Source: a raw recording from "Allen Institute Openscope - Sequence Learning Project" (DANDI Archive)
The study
Head-fixed mice on a running wheel passively watch three 2 s greyscale natural movie clips (A, B, C) while a two-photon microscope images four visual cortical areas at two depths each. The project asks whether cortical neurons come to predict a learned sequence, and whether this is common to several areas.

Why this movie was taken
It is one excerpt of many, not chosen for its content, from a training session with no earlier A-B-C training on record. An awake male mouse (680787, 100 days; Cux2-CreERT2;Camk2a-tTA;Ai93) sees repeats 187-197 of 500, 19 min in. The area is posteromedial visual cortex (PM), 261 µm deep. GCaMP6f in upper-layer excitatory neurons brightens when a cell fires. Left: fluorescence. Right: the same field as dF/F against each pixel's median in this clip, black 0%, white +44%; activity lasting most of the clip can be hidden. Flickering speckle is noise. There are 142 frames, about 0.42 s apart, over 59.26 s; pixels 1.2 µm. A starts at -1.2 s, B at 0.8, C at 2.8, then the cycle repeats about every 6 s without gaps. The mouse runs throughout (3 s means 26-40 cm/s). Four raw frames are averaged per frame, motion-corrected, cropped, shrunk and smoothed, blurring fast events.

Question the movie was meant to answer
Which PM cells change brightness, when, and is there any relation to the clips?

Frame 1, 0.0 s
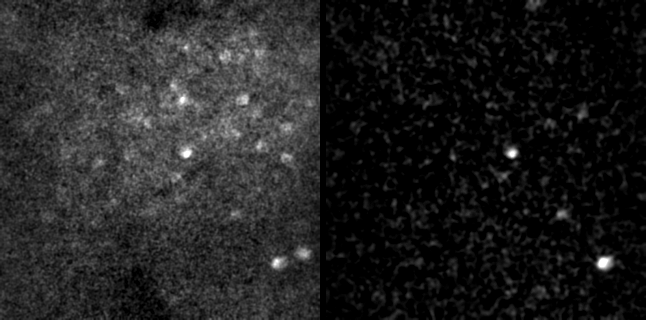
PM is a higher visual area that receives input from primary visual cortex, and this plane holds its upper-layer excitatory neurons, whose spikes depend on visual drive, local recurrent and inhibitory circuits, and running state. When one of them fires, calcium enters through voltage-gated channels and binds GCaMP6f, so its soma brightens within a few hundred milliseconds or less and then fades over roughly a second. The repeating A-B-C cycle asks whether cells lock to a clip or, with experience, come to anticipate the next one; this session can show recurrence, but not by itself learning.

Now, 1.2 s into clip A with the mouse running, activity is sparse. Two somata stand well above their own clip medians, one in the middle of the labelled group and one in an isolated close pair, so both have probably fired a burst within the last second or so. A third cell, between them, is only faintly raised. The active cell's partner in the pair is bright in raw fluorescence yet barely changed in dF/F, as are most visible somata, which fits high resting indicator or calcium, or sustained firing absorbed into the median. One frame cannot separate a response to A from spontaneous or running-related firing; return at the same phase every 6 s would favour the clip.

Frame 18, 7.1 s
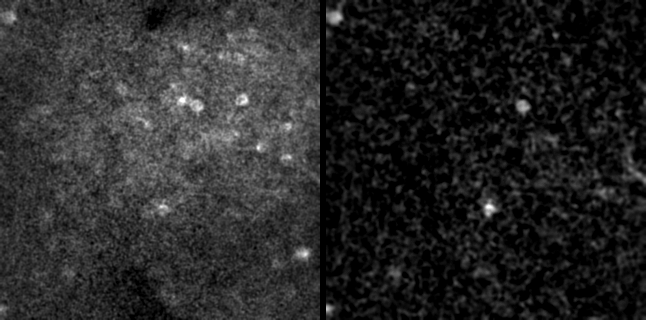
PM activity passes among small, changing sets of neurons, with most labelled cells staying near their own medians. The two strongly active cells dim by 0.8 s, when another soma in the group brightens at the A-to-B change and gives the largest transient so far, peaking 0.5 s into B. By 2.5 s it has nearly faded and a neighbour is weakly raised; the short decay fits a brief burst followed by calcium extrusion and unbinding from GCaMP6f.

The active cell of the isolated pair is already at a new peak at 2.9 s, 0.1 s into C, and fires again more weakly at 5.5 s, 0.7 s into A, a little earlier in A than at the start. Its spikes in C argue against preference for A alone, and the averaging cannot place them before or after the B-to-C change. A cell far out on the flank is faintly raised at 3.4 s, early in C, and a cell at the opposite field edge is strong at 5.5-5.9 s in A. The middle cell does not return in this A.

Now, 0.3 s into B, two other group cells and a corner cell are raised, while the strong earlier B cell is silent although it was already bright by this phase. Thin processes also stand out, which could be active neurites, since resting somata keep their contrast.

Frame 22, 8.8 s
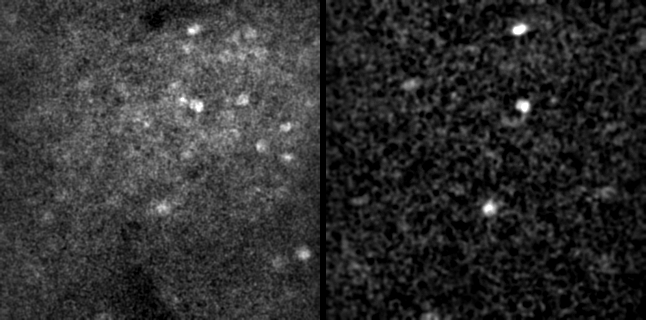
Different PM neurons carry this second pass through B, and two of them appear to fire in separate bouts rather than in one sustained response. The central group cell, moderately raised at 7.1 s, peaks around 7.6 s, falls to a low level by 8.4 s, then is strong again at 8.8 s; its immediate neighbour does not follow. The lower group cell instead dips at 7.6-8.0 s and recovers. A third soma, near the dark vessel-like gap, switches on strongly only at 8.8 s. The strong cell from the first B does not repeat at its earlier phase, so its link to that clip weakens.

The shared rise at 8.8 s falls at the B-to-C change. Given calcium and averaging delays, firing probably began late in B or right at the transition; one coincidence cannot show anticipation. Shared input or a running-related change is possible. The two group cells dip at different times while resting somata keep their contrast, so pauses in firing explain the dips better than a focus shift. The whole field brightens by about a tenth at 8.8 s, far too little to produce these transients.

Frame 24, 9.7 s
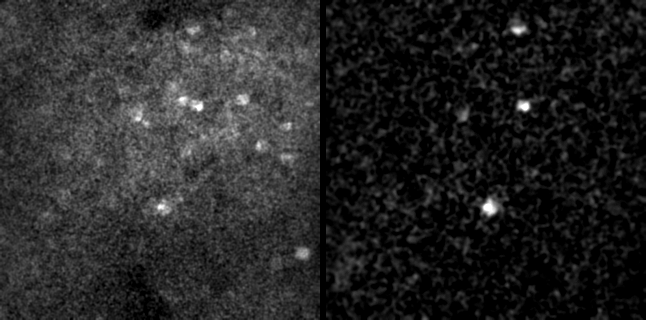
The central PM neuron probably fires its strongest burst of this bout in the first half second of C: its GCaMP6f signal climbs beyond the 8.8 s level to a large peak at 9.2 s, then falls by 9.7 s while staying well above its median. That fast rise and partial fall fit a burst followed by calcium clearance; its immediate neighbour again barely changes in dF/F. The lower cell instead stays high throughout, suggesting continued firing or repeated bursts rather than one brief event.

The soma near the dark gap loses about half its signal at 9.2 s and partly recovers, as separate bursts would produce. A cell on the other side of the group is faintly raised only now.

The first sign of clip locking is a small one. The cell far out on the flank that was faintly raised at 3.4 s, 0.6 s into the first C, brightens again at 9.2 s, 0.4 s into this C, and has faded by 9.7 s. The isolated-pair neuron, in contrast, shows no strong rise at the phase of C where it fired in the first cycle, so any response to C is unreliable. The central cell's next test is the following B-to-C change, near 14.8 s.

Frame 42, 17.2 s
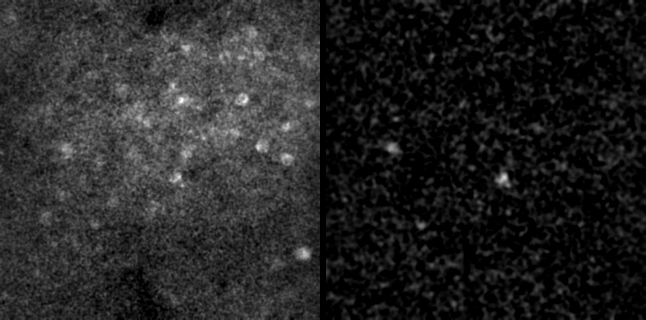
PM keeps handing activity from one small set of upper-layer neurons to another, but a few cells begin to return with the clips. Of the three cells strong at 9.7 s, little signal remains by 10.9 s, as expected once firing stops and calcium is cleared. By then a soma on the far side of the group is very bright, having probably fired around the C-to-A change; it peaks at 11.3 s and is weaker at 12.2 s. By 13.4 s, early in B, almost nothing stands out.

The central neuron fails its test, staying silent across the B-to-C change. The lower neuron does better: after a brief burst at 12.6 s it rises from 14.7 s to 15.6 s, 0.8 s into C, overlapping its phase in the previous C. The far-flank cell brightens 0.3 s into C, its third C in a row. A soma strong at 14.7 s, late in B, is the neighbour that was weakly raised late in the first B.

A different flank soma jumps at 16.4 s, late in C, peaks at the C-to-A change and is fading at 17.2 s. The earlier C-to-A cell is absent, while a cell at the lower edge of the group is now rising in A. Some firing therefore keeps a clip phase, alongside much that has not repeated.

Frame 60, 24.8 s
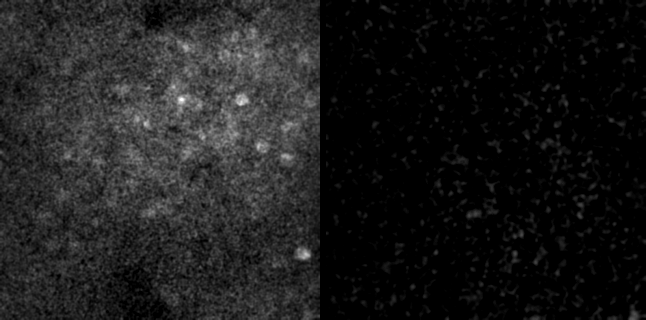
PM activity stays sparse, and two neurons fire together late in A. At 18.1 s, 1.3 s into A, the cell at the lower edge of the group peaks while a soma beside the upper dark area jumps from near its median; both are weaker 0.4 s later. The isolated-pair neuron has fired just before, 0.9 s into A, as it did in the second A at 5.5 s.

Two outlying somata on one flank give large, brief transients, one at 18.5 s, late in A, and another peaking at 19.3-19.8 s, 0.5-1.0 s into B; each fits a short burst and quick calcium clearance. A third flank cell, bright at the C-to-A change at 16.8 s, fires again at 22.3-22.7 s late in C, so it returns to nearly the same clip phase.

At 21.0 s no neuron is strongly raised, so the shared rise at the 8.8 s B-to-C change again fails to recur. The far-flank cell nevertheless brightens 0.6 s into C, for the fourth C running, and the lower group cell rises with an upper neighbour at 21.9 s. At 23.5 s, early in A, a group soma and a corner cell brighten and then fade. Now, at B onset, nearly every cell sits at or below its median. Responses that keep a clip phase but skip some cycles fit better than purely spontaneous firing.

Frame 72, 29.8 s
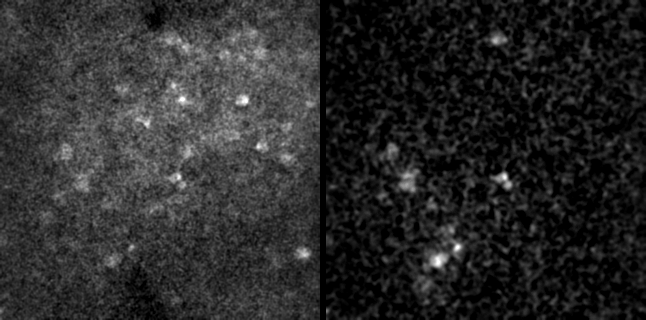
The lull ends and PM activity again passes from neuron to neuron, then spreads to several cells at once. A corner soma brightens through B, peaks at 26.1 s and is still raised at 26.5 s, when a cell on the same margin flares; both are near baseline by 27.3 s. Two adjacent somata below the group rise modestly across the B-to-C change. In mid C an opposite-margin cell peaks at 28.2 s and has almost gone by 29.0 s, as expected after a short burst.

A flank soma is very bright at both 28.6 s, late in C, and 29.0 s, 0.2 s into A, so its firing clearly began before A. It is the neuron that was bright at the two previous C-to-A changes, and three in a row make a clip-linked response likely.

Now, 1.0 s into A, it has faded, while a neighbour, two cells beside the lower dark gap, the lower-edge cell and the soma by the upper dark area are raised. The last two also rose together late in the A at 18.1 s. Visual drive from A could recruit them; a running-related input is possible, but a focus shift is unlikely because resting somata keep their contrast. Recurrence in the next A, near 35.8 s, would strengthen the case for the cells seen here for the first time.

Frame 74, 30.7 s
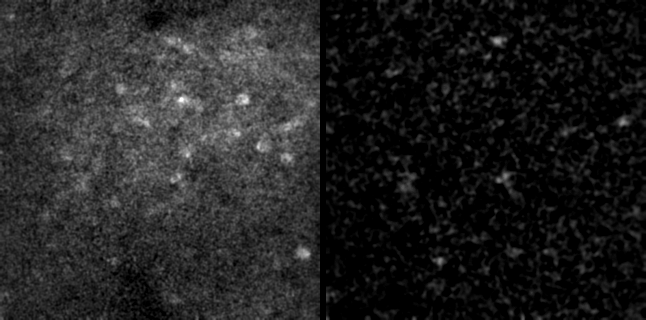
The shared rise in A breaks up: PM neurons that were raised together now follow separate courses. At 30.3 s, 1.5 s into A, two well-separated somata climb to strong peaks, one of a close pair at the lower edge of the group and one near the dark area at the opposite end of the field. Both were already raised at 29.8 s, so they probably kept firing or fired again. They are the same two that peaked together 1.3 s into A at 18.1 s, although they did not peak in the A between, so a response to late A that skips some cycles becomes likely.

Meanwhile the two cells beside the lower dark gap fade, the smaller one almost completely, and the flank neighbour declines more slowly. Opposite changes in the same frame argue against a simple shared brightness change.

Now, just before B, all these cells are weak. Stopped firing and calcium clearance are enough to explain it: brief transients in this recording typically lose about half their signal in 0.4 s, some much more, and resting somata keep their contrast. A faint signal also appears along a process on the flank, which may be an active neurite.

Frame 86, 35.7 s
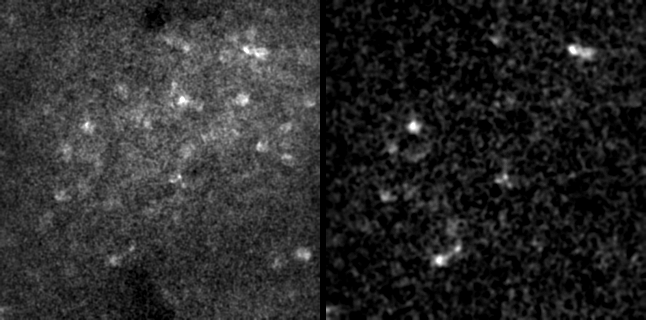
PM neurons fire in an overlapping relay through B and C, then a shared rise in A recurs. The flank soma that burst early in the B at 19.3 s does so again 0.7 s into this B and fades over about 1.7 s. Two group cells follow later in B and are weak by early C, when a group soma that is already bright at rest rises with a top-margin cell. The bright soma stays near its peak from 0.8 to 1.7 s into C and is close to its median by 35.7 s, a long plateau that suggests repeated firing.

The C-to-A flank neuron climbs in mid C and peaks just as A begins, its fourth such bout in successive cycles. Because it rises within C each time, late-C images or the approach of the change could drive it; the fixed order cannot separate these.

Now, 0.9 s into A, the two cells beside the lower dark gap return, close to their 29.8 s phase, and the lower-edge cell is raised as well. That strengthens the case for an A response in them. A different flank soma and an upper pair are also raised, without having done so in the last A. The field is brighter in this frame, but resting somata keep their contrast, so a focus shift is an unlikely cause of the recurrence.

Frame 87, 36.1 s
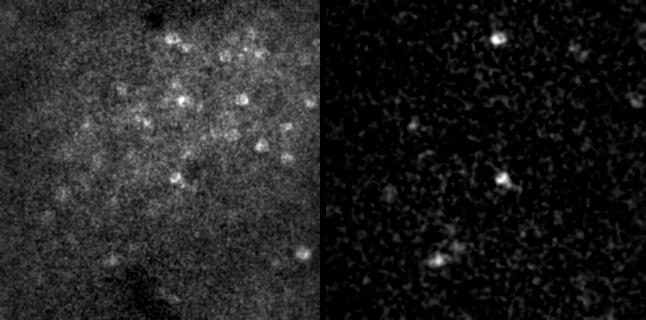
Two PM neurons now dominate 1.3 s into A, and they are the same two that peaked together at 18.1 and 30.3 s, 1.3-1.5 s into earlier As. The lower-edge group cell and the soma near the upper dark area both climb from moderate to strong signals within 0.4 s, while the upper pair and flank soma fade. The cells beside the lower dark gap decline too, the smaller one more, so the order of the last A largely repeats. Three joint peaks at nearly one phase, in two distant cells, are good evidence for responses to successive parts of A. The skipped A at 24 s shows that they are not fully reliable, and a running effect would have to recur at this phase to mimic them.

The upper pair's drop leaves about a quarter to a third of its signal after one frame, which short calcium transients in this recording can do. Resting somata keep their contrast here, so a focus shift is not needed to explain the opposite changes. Both leading somata stand far above their own clip medians, which fits added calcium from fresh spikes.

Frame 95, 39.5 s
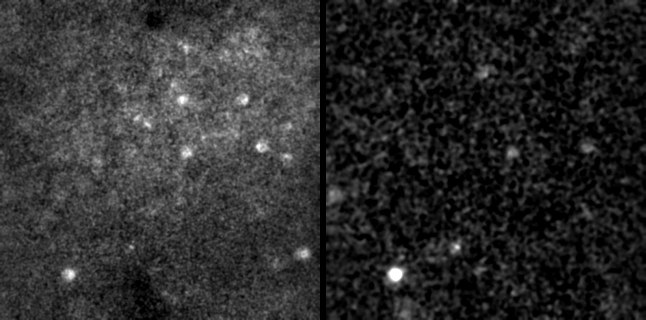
The two PM neurons that dominated late A fade quickly: by 1.8 s into A the lower-edge cell is back near its median and the upper one has lost half its signal. The lower-edge soma is always dim at rest, so it also disappears from raw fluorescence. A brief burst that stops, followed by GCaMP6f decay, explains this, since short transients here typically lose half their signal in one 0.4 s frame and some lose three quarters.

During B, somatic activity is sparse. A patch of fine spots at an upper margin appears at 37.0 s, at the A-to-B change, and fades after 38.2 s; it may be active neuropil, dendrites or axons.

By 39.1 s, 0.2 s into C, a lower-corner soma, a flank soma and a member of the isolated pair are raised. The pair cell, the one active at the start of the first C, had already begun to rise at 38.7 s, late in B, and fades by 39.5 s. It returns to this phase after giving no strong response in the Cs between. The corner neuron instead climbs to a very strong peak, probably a burst of spikes, while the middle group cell is moderately raised.

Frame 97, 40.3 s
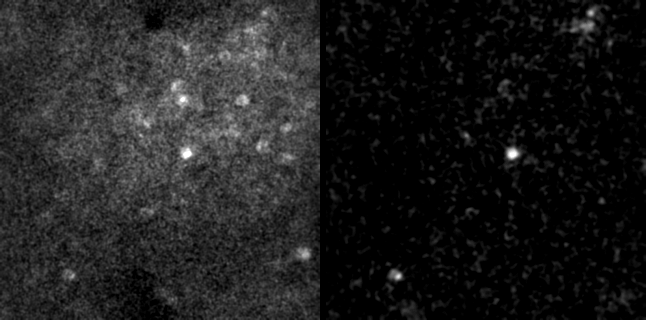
PM activity passes from the lower-corner neuron to a group soma as C runs on. The corner neuron's GCaMP6f signal holds near its peak at 39.9 s and then halves by 40.3 s, as expected when a burst ends and calcium is cleared.

The group soma, moderately raised at 39.5 s, is near its median at 39.9 s, then reaches a strong, compact peak by 40.3 s, 1.5 s into C. A new burst within the last 0.4 s or so is the likeliest cause, because the surrounding background dims meanwhile. It is the middle cell that was strong at the very start of the movie, in A, and not the resting-bright soma that led the previous C. Its two rises within this C suggest separate bouts of firing, and it can be tested again near 45.5 and 46.3 s.

A small soma and a diffuse patch in the upper corner also brighten; the patch could be active neuropil. The small spot near the lower dark gap, the cell that was raised in the last A, vanishes within 0.4 s. That is at the fast end of calcium decay here, and it shows that this cell also fires outside A.

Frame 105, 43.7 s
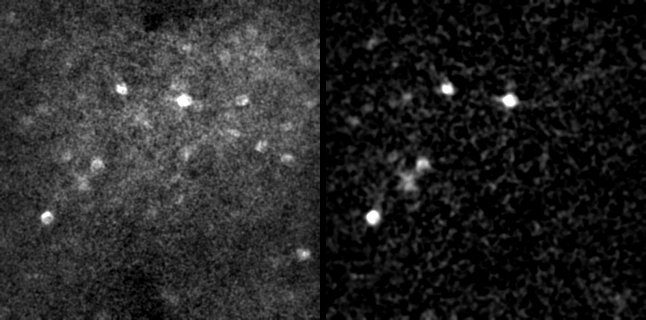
PM neurons hand activity on through A, then several fire close together around B onset. The group soma and corner neuron are weak by A onset. A soma at the field's flank edge is very bright from 0.8 to 1.6 s into A, weakens by 2.0 s and is gone 0.5 s into B, consistent with sustained or repeated spiking and then calcium clearance.

The soma near the upper dark area rises at 1.2 s into A, close to its phase at 18.1, 30.3 and 36.1 s, and stays near its median in B and C. A response to late A is now the best explanation for this cell. Its lower-edge companion stays silent, so the two are not simply yoked.

At 42.9 s, right at the A-to-B change, two neighbouring somata on the opposite flank fire together. One is gone by 43.3 s; the other, the cell that led the first B, peaks then, 0.5 s into B as before, and declines gradually. By 43.7 s two more somata strengthen and the resting-bright central neuron jumps to a strong peak, probably a fresh burst. The diffuse patch beside the flank cells brightens too, as neuropil or an out-of-focus cell would. The C-to-A flank neuron did not fire at this cycle's C-to-A change.

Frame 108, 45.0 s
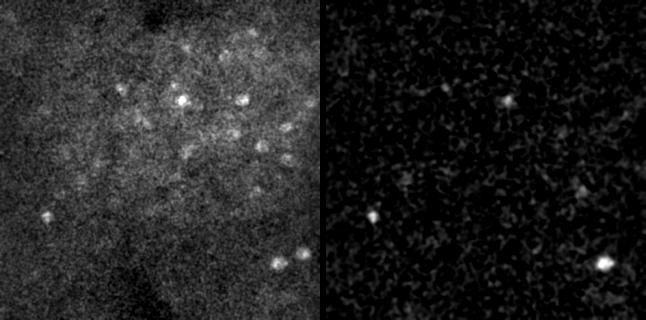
PM activity moves from the B neurons to one member of the isolated pair as C begins. That soma, undetectable in dF/F at 44.6 s, is very bright at 45.0 s, 0.2 s into C, while its resting-bright partner barely changes, so a fresh burst is likelier than a focus shift. It is the same cell that was active early in the first and previous C, which makes this two successive cycles and strengthens the case for C. It also fired 0.7-1.2 s into A in some cycles and missed several C starts, so the preference is neither exclusive nor reliable. The averaging cannot place the spikes just before or just after the transition. It should be tested again near 51 s.

The B cells wind down at different rates. The resting-bright central soma declines gradually, as calcium clearance predicts, while a lower flank soma stays high until 44.6 s and then drops, suggesting longer firing. The upper group soma falls by 44.1 s and partly returns at 44.6 s, as does the early-B flank soma beside the diffuse patch. The other active cells hold through that dip and resting somata keep their contrast, so a brief shared pause in firing is likelier than focus movement.

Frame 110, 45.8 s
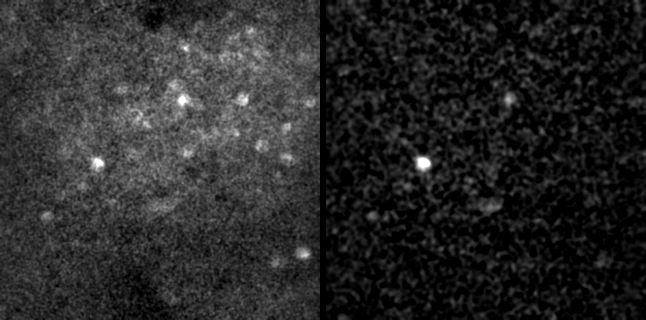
PM activity moves early in C from the isolated-pair neuron to a soma on the opposite flank. The pair cell's GCaMP6f signal falls to a moderate level by 45.4 s and is almost at its median by 45.8 s, 1.0 s into C. That fits a short burst with no further strong firing, followed by calcium clearance, and its partner stays bright, so focus loss is unlikely there. The lower flank B cell also keeps fading.

The new soma was only diffusely raised at 45.4 s, with a fainter streak beside it, then becomes compact and very bright within 0.4 s. A strong burst is likeliest, as no other cell brightens comparably. It is the same neuron that peaked 0.5 s into B at 1.3 and 43.3 s, so it is not driven by B alone.

Two cells at 45.4 s, 0.5 s into C, are returns. The far-flank margin cell fires at the phase it kept in the first four Cs, now without a strong response in the three between. The middle group cell is raised as it was 0.6 s into the previous C. The resting-bright central neuron stays modestly raised, perhaps through low-rate firing. The broad patch now appearing below the group could be neuropil.

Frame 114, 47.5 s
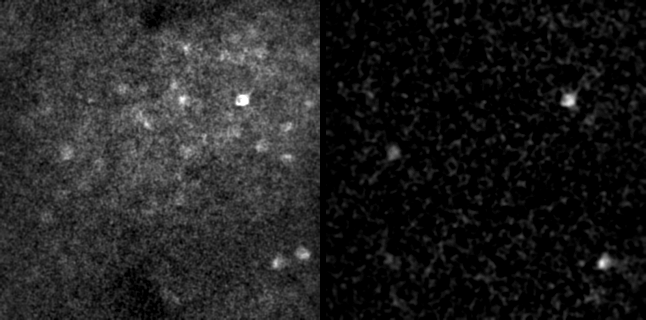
PM activity moves between two neighbouring flank neurons late in C, then to two distant neurons early in A. The soma that peaked at 45.8 s loses much of its signal by 46.2 s, holds a moderate level at 46.7 s and is gone by 47.1 s. Its neighbour rises by 46.2 s and peaks just before A. This is the C-to-A flank neuron, firing at its usual phase after missing one cycle, so its link to late C holds. Its signal spreads toward the close neighbour that fired at 42.9 s, so the fading signal at 47.5 s probably includes both. The resting-bright central neuron returns to its median as the soma beside it rises briefly, and another group soma appears at 46.7 s and is gone by 47.5 s.

Now, 0.7 s into A, a group soma and the isolated-pair neuron both jump from near their medians within 0.4 s, which favours fresh bursts. The pair neuron fired at nearly this phase of A at 5.5 and 17.7 s too. Its bursts so far gather at two points of the cycle, the start of C and about a second into A, which fits a response to both clips better than firing independent of them.

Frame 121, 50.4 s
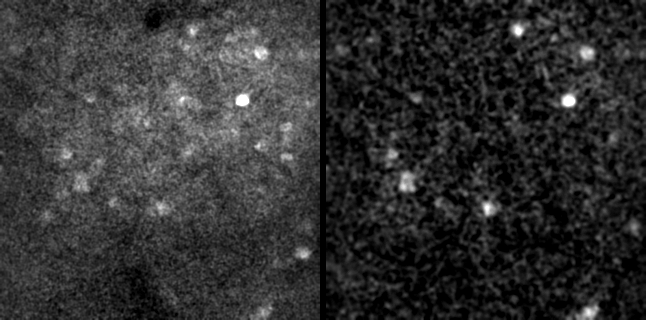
PM's activity in A winds down, and a flank neuron takes over at the start of B. The group soma and the isolated-pair neuron fade over about 1.3 s as calcium is cleared, while the pair's partner stays bright. Late in A, a soma beside the lower dark gap and a cell at the field edge flash at 48.3 s, and the soma by the upper dark area is weakly raised, at its usual phase.

The flank neuron, near its median at 48.3 s, is intensely bright at 48.8 s, just as B starts. Its close neighbour joins by 49.2 s, 0.3 s into B. The same two cells fired together at the previous A-to-B change, so this is a repeated sequence; late-A images or the change itself could drive it, and the averaging cannot tell which. The first stays high to 50.0 s, suggesting repeated firing, while the second halves by 50.0 s. The patch between them persists. An upper flank cell bursts 1.1 s into B, near its weaker rises in some earlier Bs.

Now, 1.6 s into B, the group soma fires again, so it is not tied to A. Three other separated somata also brighten. Shared input could recruit them; the whole field is brighter by roughly a tenth, which exaggerates this only slightly.

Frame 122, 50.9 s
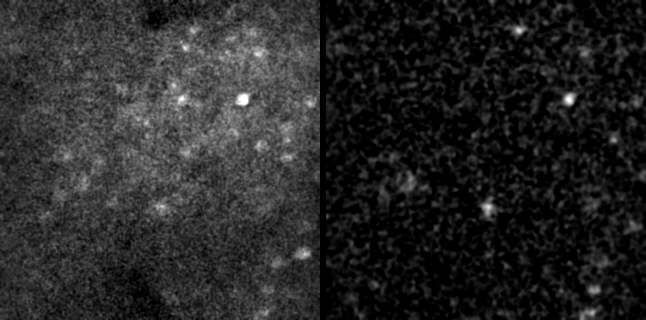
PM's shared late-B activity winds down as C begins, with no new strong burst. The strongest group soma loses about a fifth of its GCaMP6f signal over 0.4 s yet stays well above its median, which fits a burst ending and calcium being cleared. A separate soma below the group falls by the same fraction, so both may still be firing at a low rate.

The soma at the group's outer upper side loses more than half its signal, and so does the patch beside the fading flank neuron. These unequal falls argue against a uniform brightness change as the whole cause, although the field does dim by about a tenth. Drops of that size in one frame are within the range of GCaMP6f decay after short bursts here.

The isolated-pair neuron is at most faintly raised 0.1 s into C, whereas it was very bright at 0.2 s into the previous C. Its test stays open, since spikes just after the transition might not register yet. A small lower-corner spot appears, too weak to interpret.

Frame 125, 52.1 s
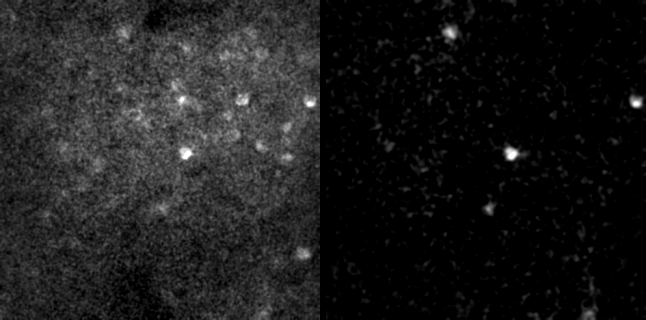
PM's late-B activity dies away, and as C proceeds several widely separated neurons fire in a staggered order. The strongest group soma is back near its median by 51.3 s, although it remains visible in raw fluorescence, and the soma below the group fades more slowly. At 51.3 s, 0.4 s into C, the far-flank cell returns at its usual phase, and the flank neuron that peaked at 45.8 s shows a moderate, earlier rise that is nearly gone by 51.7 s.

A margin neuron then jumps to an intense peak within 0.4 s at 51.7 s, 0.9 s into C, and is already weaker at 52.1 s, which fits a short burst. It is the edge cell that fired through A at 41.6-42.5 s, so it is not specific to C. The central-lower group soma rises at 51.3 s, dips, then becomes very bright; it was raised about 0.5 s into the two previous Cs as well, which supports a link to C. A soma on the other side of the upper dark area from the late-A cell also builds up.

The isolated-pair neuron fails its test: it stays near its median 1.3 s into C while its partner remains visible. C therefore recruits some cells repeatedly and others only in some cycles.

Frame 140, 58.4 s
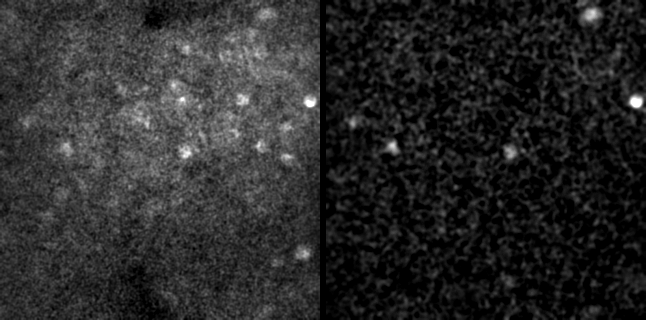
PM quietens through A and B, then three neurons from the last C-to-A bout fire again late in C. The central-lower group soma and the C-to-A flank neuron are very bright at 53.0 s, 0.2 s into A. The flank cell was already raised in C, so its firing probably began before A. It is nearly gone by 53.4 s, while the group soma recovers to a second peak at 53.8 s, probably from renewed firing, and then fades. The soma by the upper dark area is weakly raised at 54.2 s, 1.3 s into A, again at its own phase.

A diffuse flank patch comes and goes in A and again in B, which could be neuropil or an out-of-focus cell; it was active in B in several earlier cycles. At 57.2-57.6 s, early in C, a lower soma and the far-flank C cell are raised, and the isolated-pair neuron is at most faintly raised.

Now, 1.6 s into C, the margin neuron is intensely bright, while the central-lower and flank somata are moderately raised. The field is brighter, but these cells stand well above it, so renewed spiking is likely. For the flank neuron this is the seventh late-C bout, which makes a link to this part of the sequence strong; for the margin neuron, two cycles cannot separate C from other causes.

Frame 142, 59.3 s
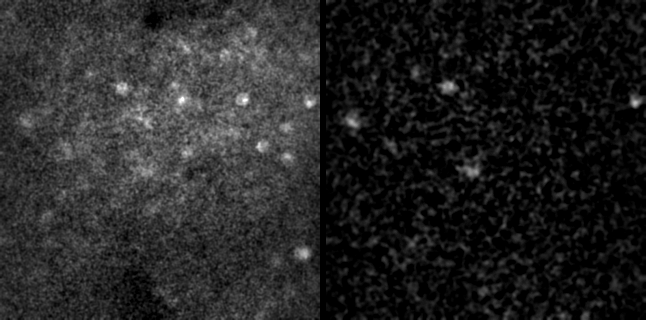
PM's late-C activity breaks up as the last A begins, and a different set of neurons carries on. The margin neuron's GCaMP6f signal declines stepwise over 0.9 s but stays above its median, as calcium clearance after a burst predicts. The C-to-A flank neuron holds until 58.8 s and is nearly gone by 59.3 s. The central-lower soma almost vanishes within 0.4 s and the upper-margin soma loses more than half its signal, as the shortest transients here do.

An upper group soma jumps from near its median to a strong peak at 58.8 s, right at the C-to-A change, then weakens. Its spikes probably began in late C, so A's images need not have driven them; it was also strong in one B. A far-flank cell builds more slowly to a peak at 58.8 s, and a diffuse soma below the group appears only now, too late to interpret.

Over the minute, PM shows sparse, shifting bursts, and within them a minority of neurons that return to their own phase of the A-B-C cycle while skipping some repeats. Clip-linked firing is therefore present, though unreliable from cycle to cycle. Whether it reflects the images themselves or expectation of the next clip cannot be told from a fixed order, so anticipation is not demonstrated.

